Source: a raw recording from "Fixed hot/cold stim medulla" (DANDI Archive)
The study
The authors image neurons of live larval zebrafish by two-photon microscopy while the water flowing past is warmed and cooled, and ask how medulla neurons represent hot and cold.

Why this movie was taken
It is one of many planes recorded one after another, each in its own run of the same sequence; it was not chosen for what it shows and may be uneventful. The larva is 6 days old, nac -/-, Elavl3-H2B:GCaMP6s. Each small spot is a neuronal nucleus, brighter when its neuron is active. One grey panel, aimed at the hindbrain; neighbouring regions may be included. Pixels 0.893 µm; 171 frames, each a 6.3 s average, 0-1068 s, so faster changes are blurred. Contrast is fixed; motion and bleaching are uncorrected, focus may drift, and fine speckle is photon noise. The picture may be rotated or mirrored. Approximate temperatures: near 24.8 °C to 35 s; cooling to 20.4 by 84 s; 24.2 by 111 s; warming to 28.9 (140-168 s) and 32.0 (200-226 s); cooling to 20.2 (314-423 s), 19.1 by 501 s; 24.4 by 556 s; warming to 30.6 (629-673 s); cooling to 26.2 (740-812 s) and 20.2 (875-926 s); warming to 27.1 (975-1016 s); 25.8 at 1055 s; 27.5 at 1068 s.

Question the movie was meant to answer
Does the activity of neurons in this plane change with water temperature, and if so where and when?

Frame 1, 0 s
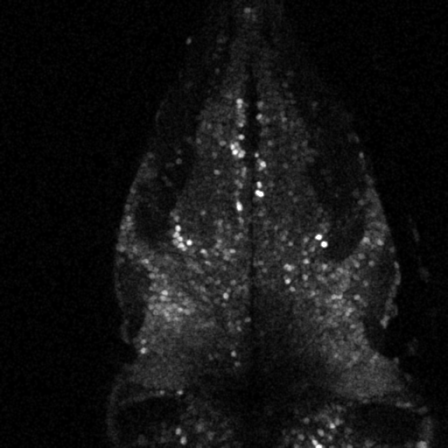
The hindbrain of this larva is at its starting temperature, near 24.8 °C, so the frame gives a baseline for its neurons. Each spot is a neuronal nucleus whose H2B:GCaMP6s brightens as calcium rises with firing. The nuclear sensor is slow and each frame averages 6.3 s, so it reports sustained activity rather than single spikes. The two halves of the brain meet at the dark midline. The tapering end probably leads toward the spinal cord, and the broad end, with neurons around darker cell-poor areas, probably reaches the midbrain.

In larval zebrafish, sensory neurons in the trigeminal ganglia and elsewhere detect warming and cooling. Their signals reach hindbrain circuits that shape swimming, so medulla neurons could encode heat, cold, absolute temperature or its rate of change. The alternating warm and cold water will test these options.

Most neurons are dim now, but some bright ones line both sides of the midline, and roughly mirrored lateral groups stand out, with more bright members on one side. These cells may be tonically active, or may simply contain more sensor. Only changes that follow the later temperature steps, beyond drift or spontaneous activity, would indicate thermal responses.

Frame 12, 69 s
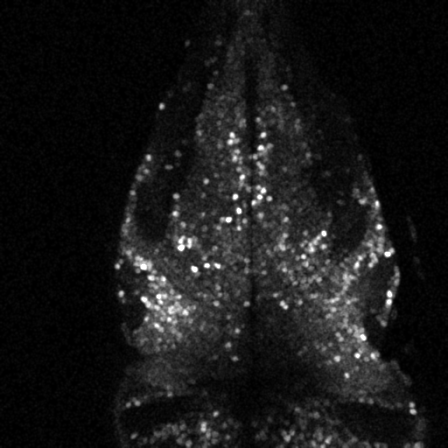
Many hindbrain neurons on both sides become more active as the water cools, which makes a cold-related response plausible. Between 13 and 25 s the pattern is fairly steady. From about 38 s nuclei brighten in the lateral groups toward the midbrain end, then by 57-69 s along both sides of the midline and in the broader lateral tissue. The rise is steepest late, with cooling still under way, so these cells may be driven by falling temperature, by the cold itself, or by both; slow nuclear calcium adds lag. The compact group beside a cell-poor area was already bright before cooling, so its activity is not clearly thermal.

Increased swimming or arousal could also recruit neurons this widely, and cooling can alter the sensor itself, though the uneven brightening argues against that alone. Rewarming will test it.

Correction: the set of visible nuclei changed abruptly by 13 s, probably through a focus shift, so 13-25 s is a better baseline than 0 s.

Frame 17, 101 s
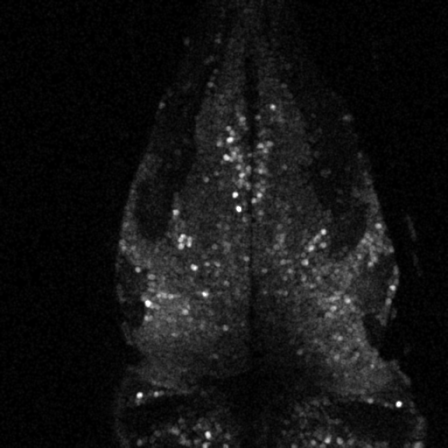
Hindbrain activity recruited by cooling peaks around 75-82 s, near the coldest point, then falls as the water rewarms. The lateral groups toward the midbrain lose most of their bright nuclei between 88 and 101 s, and scattered medial cells dim too. At 94 s the water is probably about as cold as at 69 s, yet these groups are much dimmer. That favours a response to falling temperature, or one that adapts to cold, over a steady readout of temperature. Slow nuclear calcium would delay the decline, so it cannot explain this difference, though falling arousal or swimming could.

Neurons along the midline decay more slowly, and a few stay bright, perhaps through longer-lasting drive. The compact lateral cluster persists but dims. A few nuclei, including one on each side at the midbrain border, brighten during rewarming and are only candidates for warming responses. Slight focus drift may contribute, but many landmark nuclei stay in place.

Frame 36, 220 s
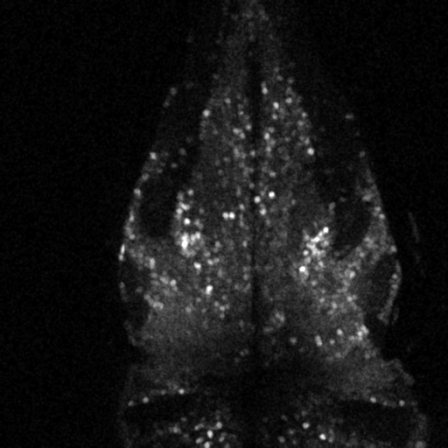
Warming recruits the compact lateral clusters, and it does so during the first ramp rather than only near 32 °C. While the water sits near 24 °C the medulla stays quiet and the midline neurons recruited by cooling fade to 138 s. From 145 to 163 s, as the water goes from about 25 to 28 °C, the clusters beside the cell-poor areas brighten on both sides, one of them by about two thirds, and they stay above their 24 °C level through 220 s. A single neuron beside that cluster brightens steadily in place from about 130 to 170 s and then stays bright, which fits real warm drive.

The set of visible nuclei also changes around 157-163 s and then flickers from frame to frame, with brighter and dimmer views alternating while the water is held near 29 °C and again as it warms to 31 °C. The strong cluster signal at 220 s is the bright phase of this flicker, with the whole medulla brighter, so it is not a clear second step. Small movements in warm water, perhaps swim attempts, could shift the depth and also add calcium. A medial pair lights up by 207 s, at a point when depth is uncertain.

The midbrain-border nuclei proposed as warming candidates are no longer standouts, which weakens that idea.

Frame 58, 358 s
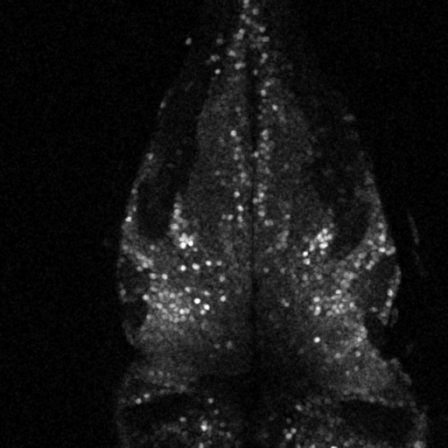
The neurons recruited by cold come back as soon as the water leaves its warm plateau, long before it is cold. The water stays between about 31.3 and 32 °C to 314 s and has only cooled to about 27 °C by 358 s. The lateral groups toward the midbrain creep up a little late in the warm plateau, then brighten from 320-333 s, one side by about a quarter between 314 and 358 s. They are now clearly brighter than when the water sat steadily near 24.4 °C, although the water is warmer. This favours a response to falling temperature, or to cooling relative to recent warmth, over a fixed cold threshold.

The warm-associated cells are not simply switched off by cooling. One compact cluster and the neuron beside it dim between about 283 and 320 s, mostly while the water is still above 31 °C, which suggests adaptation or a slow change of depth; the other cluster stays bright. The medial pair also stays bright past 330 s and weakens only by 358 s. Scattered nuclei toward the spinal cord flicker while temperature hardly changes, so their dimming cannot be read as loss of heat.

Neurons at the spinal end brighten gradually between 333 and 358 s as the view drifts, so depth may explain them.

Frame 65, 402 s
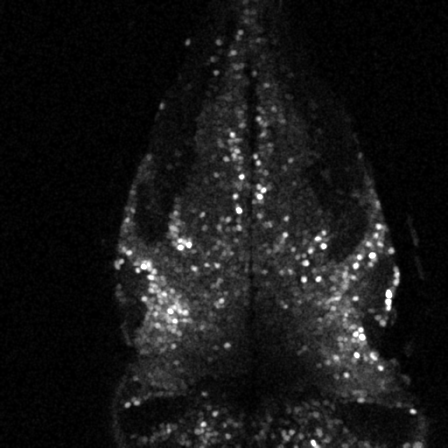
The lateral hindbrain groups toward the midbrain keep gaining activity on both sides as the water cools from about 27 to 22 °C. One side rises by about a third between 358 and 402 s, and the outer-edge nuclei and midline rows brighten with it. At 402 s, with temperature falling, the lateral signal is well above that at 101 s, when the water was at much the same temperature but warming. The direction of change therefore matters as well as the temperature itself, although arousal could add to the rise.

The compact clusters beside the cell-poor areas hold nearly steady, so the gain is selective rather than a general effect of cold on the sensor.

The visible nuclei turn over gradually during this stretch: spinal-end neurons fade, others appear near the midline, and the clusters change membership. No single step is abrupt, so a slow drift in depth is likely, and single cells cannot all be followed. The outer-edge nuclei on one side brighten smoothly from about 364 s through 402 s, in step with the lateral groups, which makes late recruitment by cooling more likely than focus alone.

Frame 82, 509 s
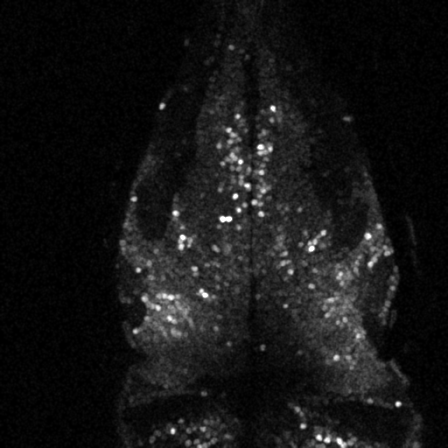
The cold-recruited lateral neurons peak as the fast cooling ends and then adapt, although the water keeps getting slightly colder. Lateral and outer-edge nuclei are brightest at 415-421 s, when the water reaches about 20.4 °C. While it drifts on toward 19.1 °C they decline on both sides. By 496 s one lateral group has lost about 30% of its gain over the 24 °C level and the other more than half, and both drop further by 509 s as rewarming begins. Falling temperature thus gives an extra early drive, with a smaller part sustained by the cold itself. Waning arousal could also contribute.

Neurons along the midline behave differently, holding their activity through the cold and forming dense bright rows by 490-509 s. A medial pair on one side goes from faint to bright between 396 and 427 s and stays bright to 509 s, a sustained response with little adaptation.

The view changes little from frame to frame, so gradual focal drift can account for only part of the contrast between the fading lateral groups and the persistent midline.

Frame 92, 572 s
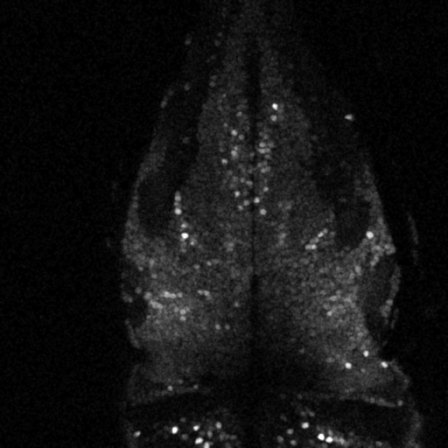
Rewarming releases hindbrain neurons from cold-related drive, much as it did after the first cooling. The lateral groups toward the midbrain are already back to their 24 °C level by 534 s, when the water is only about 22 °C, and they stay there to 572 s. They were far brighter at that same temperature during cooling, so they depend on the direction of change. The rows along both sides of the midline, dense at 509 s, fall later, between 521 and 534 s, and stay sparse. The compact clusters beside the cell-poor areas remain visible but dim, so arousal could also be falling.

Spinal-end and outer-edge nuclei appear at 521-528 s and are gone by 534-540 s, so a passing movement or focus shift probably explains them and may sharpen the midline drop. The bright medial pair fades with that change and does not return, which fits the end of its cold response, though depth remains possible.

A few neurons between the midline and one lateral group are bright at 521-547 s and fade by 572 s, perhaps a transient warming response. Near the midbrain border, a few nuclei on one side stand out at 559-572 s, with the water now steady near 24.5 °C.

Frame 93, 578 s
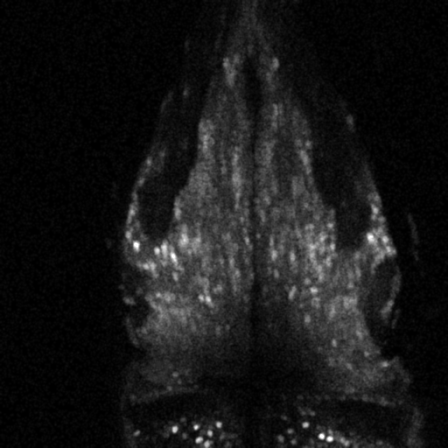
The larva probably makes a vigorous swim attempt, and its medulla lights up with it, although the water has been steady near 24.5 °C for about 20 s. Nuclei that were round at 572 s are drawn out along the head-tail axis at 578 s, which shows the hindbrain moving within the frame. Smearing spreads light without adding any, yet the medulla as a whole is about 70% brighter, while the midbrain is unchanged in brightness and stays sharp. A rise in calcium across hindbrain neurons explains this better than a change of depth alone.

The compact clusters beside the cell-poor areas do not vanish but roughly double in brightness as they blur. The lateral groups toward the midbrain, which respond most to cooling, brighten only slightly, so this burst recruits a different balance of cells from that seen in cold. The midline rows can no longer be resolved as single nuclei.

The still midbrain suggests that the hindbrain bends or tilts relative to a steadier head end. With temperature steady, the event is most likely spontaneous or a delayed consequence of the earlier rewarming, and it shows how strongly motor activity or arousal can drive these neurons.

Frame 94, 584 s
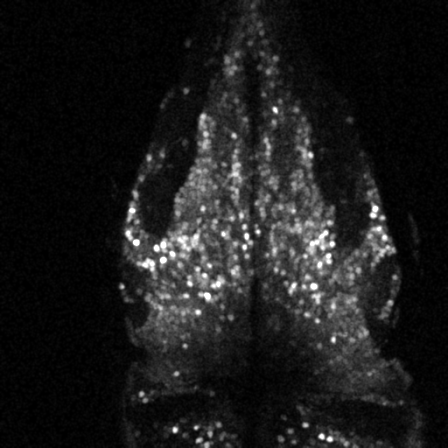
The movement has stopped, but the hindbrain is more active than at any earlier moment. Nuclei are round and sharp again at 584 s, and the medulla is about two and a half times as bright as at 572 s. The compact clusters beside the cell-poor areas are nearly three times as bright and the midline rows about twice, on both sides, while the midbrain keeps both its places and its brightness. Re-sharpening cannot raise the average light of a region, so this is probably a large calcium rise that continues after the swim attempt.

The lateral groups toward the midbrain gain only about a fifth, so the burst is not the pattern recruited by cooling. The water is still steady near 24.6 °C, so neither warming nor cooling is an immediate cause. Motor command, sensory feedback from the movement and arousal are the likely drivers.

The hindbrain has probably also settled at a slightly different depth, since many nuclei do not match those before the event and outer-edge neurons are in view on both sides. Some single-cell changes may therefore be new cells rather than newly active ones.

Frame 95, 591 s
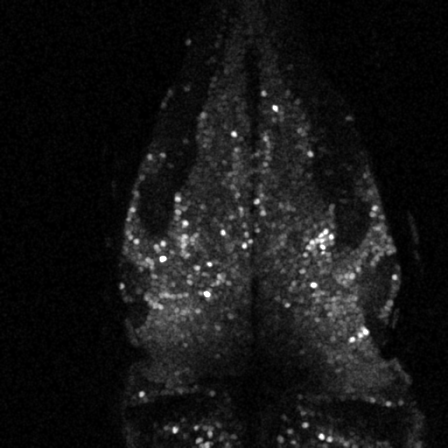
The hindbrain burst collapses within one frame while the water stays near 24.6 °C, which marks it as a brief motor- or arousal-related event and not a thermal response. The medulla loses roughly four fifths of its extra brightness between 584 and 591 s. A nuclear calcium sensor can account for much of this: a nuclear GCaMP3 in cultured neurons decays with a half-time of about 2 s [PMC4244806], and H2B:GCaMP6s is probably somewhat slower. A small return in depth or tilt probably helps, since whole groups vanish while others appear.

The loss is uneven. The rows beside the midline and the bands toward the spinal cord fade most. The compact clusters stay well above their level at 572 s, especially one of them, and bright neurons persist along the inner edge of the opposite cell-poor area and in a small group toward the midbrain. Since the water is steady, these cells are better read as carrying lingering activity after the swim attempt than as candidates for warming responses.

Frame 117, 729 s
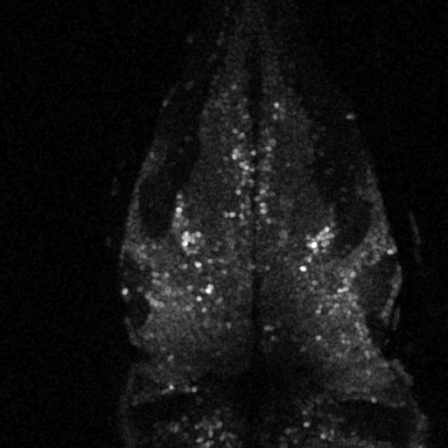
The compact lateral clusters beside the cell-poor areas follow the second warming. After the swim-related burst they settle back, reaching their lowest level at about 641 s, when the water has just begun to warm. They brighten on both sides by 653 s, near 28 °C, and remain raised at 729 s with the water steady near 31 °C. Compared with 641 s, one is about a quarter and the other about a third brighter at 729 s. The neuron beside one cluster, already bright after the burst, brightens a little more by 660 s and holds. A repeat of the first warming's pattern makes warm drive likely, though arousal could carry it.

The lateral groups toward the midbrain, strong in the cold, fall slightly during warming and stay low, so heat and cold favour different cells. Midline rows stay visible at a low, steady level.

The warm medulla is also restless. Nuclei brighten and blur at 653, 666 and 685 s, then the earlier pattern returns, which suggests repeated brief movements, perhaps swim attempts. They exaggerate the cluster signal in single frames, but the clusters remain raised between them. Nuclei along the inner edge of one cell-poor area persist from 591 s.

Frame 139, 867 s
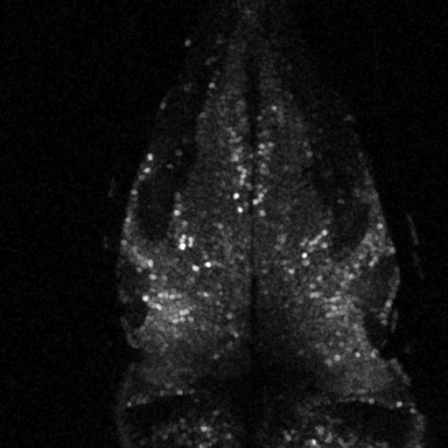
As the water cools from its second warm plateau, the medulla swaps warm-associated for cold-associated activity while still above 25 °C. The compact clusters beside the cell-poor areas hold to about 754 s, then lose about a fifth to a third of their brightness by 842 s, which fits falling warm drive.

The lateral groups toward the midbrain do the opposite. One side begins to brighten by 760-773 s, near 29 °C, and peaks at 811-817 s, about 40% above its level at 754 s, just as the faster cooling ends near 26 °C. It then falls back by 842 s although the water continues to drift down to 25.4 °C. A response that rises during cooling and wanes when cooling slows points to sensitivity to the rate of change, not to a cold threshold. The other side gives a smaller, noisier rise. By 867 s the lateral signal edges up again near 24.7 °C.

Midline rows change little apart from a brief gain at 823 s. Outer-edge nuclei enter the view at times and the set of visible cells drifts, so depth affects individual cells, but it does not easily produce opposite trends in clusters and lateral groups.

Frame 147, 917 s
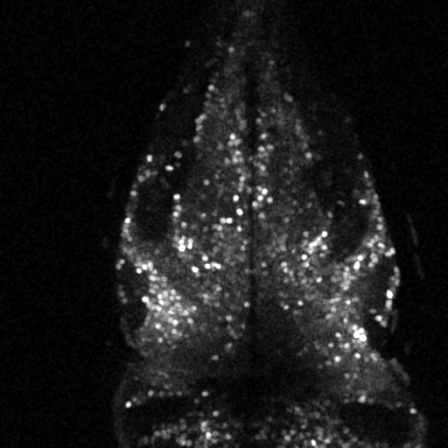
The third strong cooling recruits hindbrain neurons again, and on time. The lateral groups toward the midbrain rise on both sides from about 880 s, as the water starts to fall more steeply from 24 °C, and keep rising to 917 s, when it is near 21 °C and still cooling. One group is then about 50% brighter than at 867 s, close to its peak in the first cooling. Midline cells follow, including a medial pair that goes from faint at 867 s to bright by 905-911 s.

Many landmark nuclei keep their places through 911 s, including the compact clusters and a short row beside one of them, so most of the rise up to then is real calcium. The repeat of the same groups at similar temperatures makes a cold or cooling response the best explanation.

At 917 s there is an additional jump: the compact clusters brighten by about a third or more within one frame, midbrain neurons gain too, and new edge cells appear. That step is less selective and probably includes arousal, a swim attempt or a small depth shift on top of the cold drive.

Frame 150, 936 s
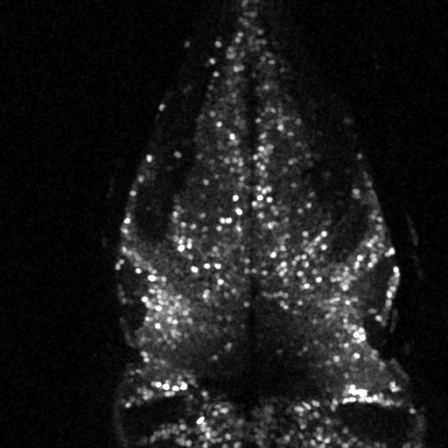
The medulla stays at its cold-driven peak as the fast cooling ends near 20 °C. From 917 to 936 s the lateral groups toward the midbrain hold within a few percent, outer-edge nuclei stay bright and midline neurons gain slightly, so there is no sign of release; the water is still drifting colder. The compact clusters ease a little after their jump at 917 s.

A new feature is the row of bright nuclei that builds along both sides of the midbrain border, first on one side at 924 s and then on both, nearly tripling the signal there by 936 s. Midbrain and spinal-end neurons brighten at the same time. The hindbrain pattern remains almost unchanged from frame to frame, so this is not an abrupt refocus. A slow tilt could bring these cells into view, but a late wave of activity linked to cold or arousal is also possible.

Several landmark pairs and trios between the midline and the lateral groups keep their places and brightness, and a few neighbours brighten stepwise from 924 to 936 s, which fits continuing recruitment.

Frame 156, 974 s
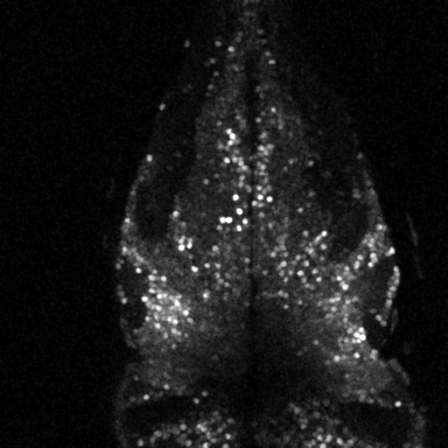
Activity across the medulla begins to decline although the water is still cold and drifting down to about 19 °C, so this is adaptation or waning arousal and not release by warming. From 949 to 974 s scattered neurons between the midline and the lateral groups dim on both sides, and outer-edge nuclei and the compact clusters ease too. Two members of a landmark trio weaken while the third stays bright, so the loss is selective.

The groups adapt at different rates. The lateral group on one side stays within about 5% of its peak and the other falls by about a tenth. Midline neurons peak at 949 s and then ease slightly, and a medial pair stays bright throughout. Part of the cold response is therefore sustained for at least 40 s of steady cold.

The midbrain-border rows and spinal-end neurons fade together, peaking at 936-942 s and largely gone by 961-974 s. Their smooth rise and fall against a nearly constant hindbrain pattern fits either a transient wave of activity or a slow tilt. A medial group stands out by 955-974 s, with no warming to explain it.

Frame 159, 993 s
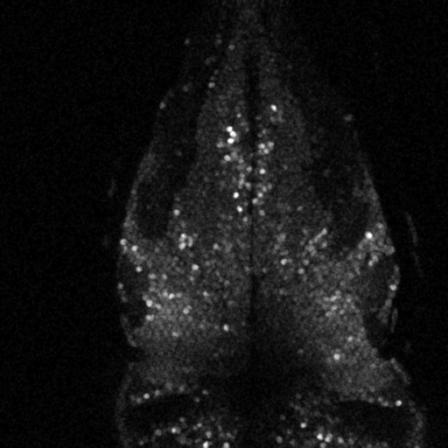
Rewarming switches off the cold-driven activity quickly, well before the water is warm. The lateral groups toward the midbrain start to dim by 980 s, one frame after the coldest point near 19 °C, and by 993 s they are back to their neutral level with the water at only about 22.5 °C. At that temperature during the preceding cooling they were clearly brighter, so a rise in temperature of a few degrees is enough to remove the drive. The same direction dependence followed the two earlier coolings, which supports a contribution from the rate of change as well as from cold itself.

The midline rows fall more slowly. In the medial group, one adjacent pair, bright throughout the cold, is still bright at 980 s and gone by 993 s, while two close neighbours stay bright, so the release is selective.

The tight cluster near the midbrain on one side largely vanishes between 980 and 986 s, and the visible midbrain cells also change by 993 s, so a small depth change probably adds to the loss.

The compact clusters beside the cell-poor areas dim too and show no warm response yet, which is expected below 23 °C.

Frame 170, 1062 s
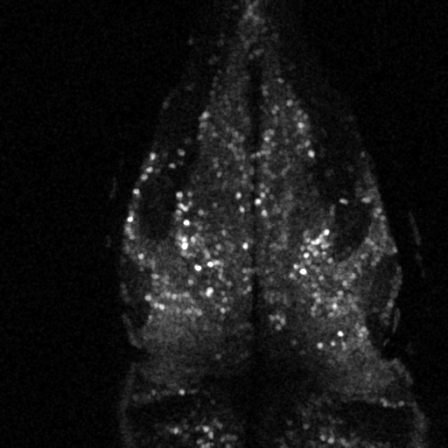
As the water warms from about 22.5 to 27 °C the medulla changes from the cold to the warm pattern for a third time. The compact clusters beside the cell-poor areas brighten on both sides at 1005 s, near 25 °C. Outer-edge cells enter the view there, so part of that jump is depth or movement, but one cluster stays about 40% above its level at 993 s through 1018 s. The neuron beside it goes from moderate to very bright by 1018 s and stays bright, as it did in both earlier warm periods. Meanwhile the lateral groups toward the midbrain sink to their low warm level.

When the water cools slightly from 1029 to 1055 s, one lateral group rises by about a fifth and the midline rows strengthen a little, a small response in the direction expected for cooling. The neuron beside the cluster does not dim with this 1.5 °C drop.

At 1062 s both clusters and many lateral neurons are suddenly much brighter, about 7 s after rewarming begins, and edge cells return. A landmark pair brightens in place, so some calcium rise is real, but the step resembles the brief bursts seen in warm water, probably swimming or arousal with a depth shift.

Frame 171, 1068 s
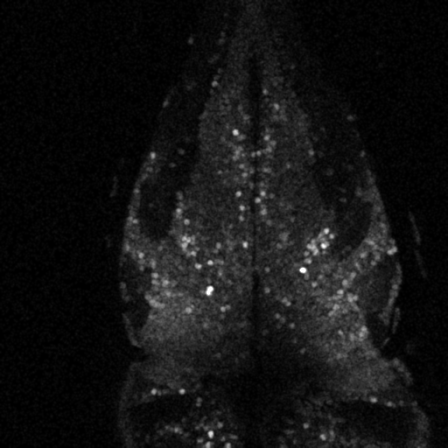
The medulla does not sustain the broad activity seen at 1062 s, even though the water is still warming to about 27.5 °C. Within one frame the compact clusters beside the cell-poor areas thin on both sides, outer-edge neurons dim, and the bright cells along the lateral margins toward the spinal cord largely vanish, returning the medulla to its quiet level. Calcium left by a brief burst could clear from nuclei on this time scale, but the hindbrain and midbrain views also change sharply, so a passing movement or depth shift contributes. A burst of swimming or arousal explains both together better than heat does.

Some neurons behave differently. The landmark pair between the midline and one lateral group stays intensely bright, as does the neuron beside the opposite cluster, while their neighbours fade. That neuron has been bright in every warm period and dimmer in every cold one, which makes it the best single candidate for warm tuning here. The pair brightens at other temperatures too, so it is less specific. Many midline nuclei keep their places, slightly dimmer. With the recording ending about 13 s into rewarming, heat, arousal and depth cannot be separated for the other cells.

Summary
In larval zebrafish, sensory neurons detect warming and cooling and drive hindbrain circuits that shape swimming. H2B:GCaMP6s reports sustained firing here, with some lag. Tonically bright midline neurons and compact lateral clusters were present from the start.

- Cooling: Each of the three strong coolings recruited the lateral groups toward the midbrain and the midline neurons, peaking as the fast cooling ended (75 s, 415-427 s, 917-949 s). Lateral activity then eased while the water stayed near 19-20 °C, more clearly in the second cold period than in the third, and returned to its neutral level within about 20-40 s of rewarming, when the water was still only 22-23 °C. A milder cooling from 31 to 26 °C also raised it (773-817 s).
- Warming: The compact clusters and a neuron beside one of them brightened in each warm period, from about 145, 653 and 1005 s.
- Movement: At 578-584 s, in water steady near 24.6 °C, the hindbrain moved and the medulla became about two and a half times as bright for roughly 10 s. Smaller bursts recurred, mostly in warm water. They probably reflect swimming or arousal.

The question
Yes, for part of the population. About 125 of 326 nuclei were at least 40% brighter in all three cold periods than near 24.6 °C, and 53 in both long warm periods; only 13 did both. The same comparison between neutral periods picked out at most two. Cold-favouring cells lie in the lateral groups, outer edges and midline, and warm-favouring cells in and around the compact clusters, on both sides. Two other planes of this fish repeat the three cold peaks, as do single planes from two other fish, although the third peak is weaker in one of them.

Cold responses are stronger than warm ones. Depth is partly confounded with temperature, because the visible cells change reversibly as the water warms and cools, so counts of single cells are approximate. Swimming and arousal were not measured. A direct effect of temperature on circuits or sensor is also possible: in one hindbrain turning circuit, mean activity falls as water temperature rises [PMC10171858]. The opposite behaviour of clusters and lateral groups argues against a uniform effect.

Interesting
1. The lateral groups signal cooling as well as cold. Near 22-23 °C they were about 40-70% brighter while the water cooled than while it rewarmed, and temperature plus its rate of change explained 84% of one group's variation, against 56% for temperature alone. Adaptation or lagged skin temperature could contribute. Confidence is moderate. Steps of varied rate with long plateaus would test it.

2. The compact clusters brighten in warmth and also strongly in the burst at 578-584 s, when temperature was steady. They may link heat to swimming rather than report heat itself. Confidence is low to moderate. Tail recording, or the same steps in paralysed fish, would separate the two, and ablation would test their role.

3. The brain shifts along its head-tail axis by about 4 µm between cold and warm in all three planes of this fish, and the view is less stable in warm water. Heating of the mount could cause the slow shift, and frequent swim attempts the instability. Confidence is moderate for the shift and low for its cause. A calcium-independent nuclear label, volumetric imaging and paralysis would test it.

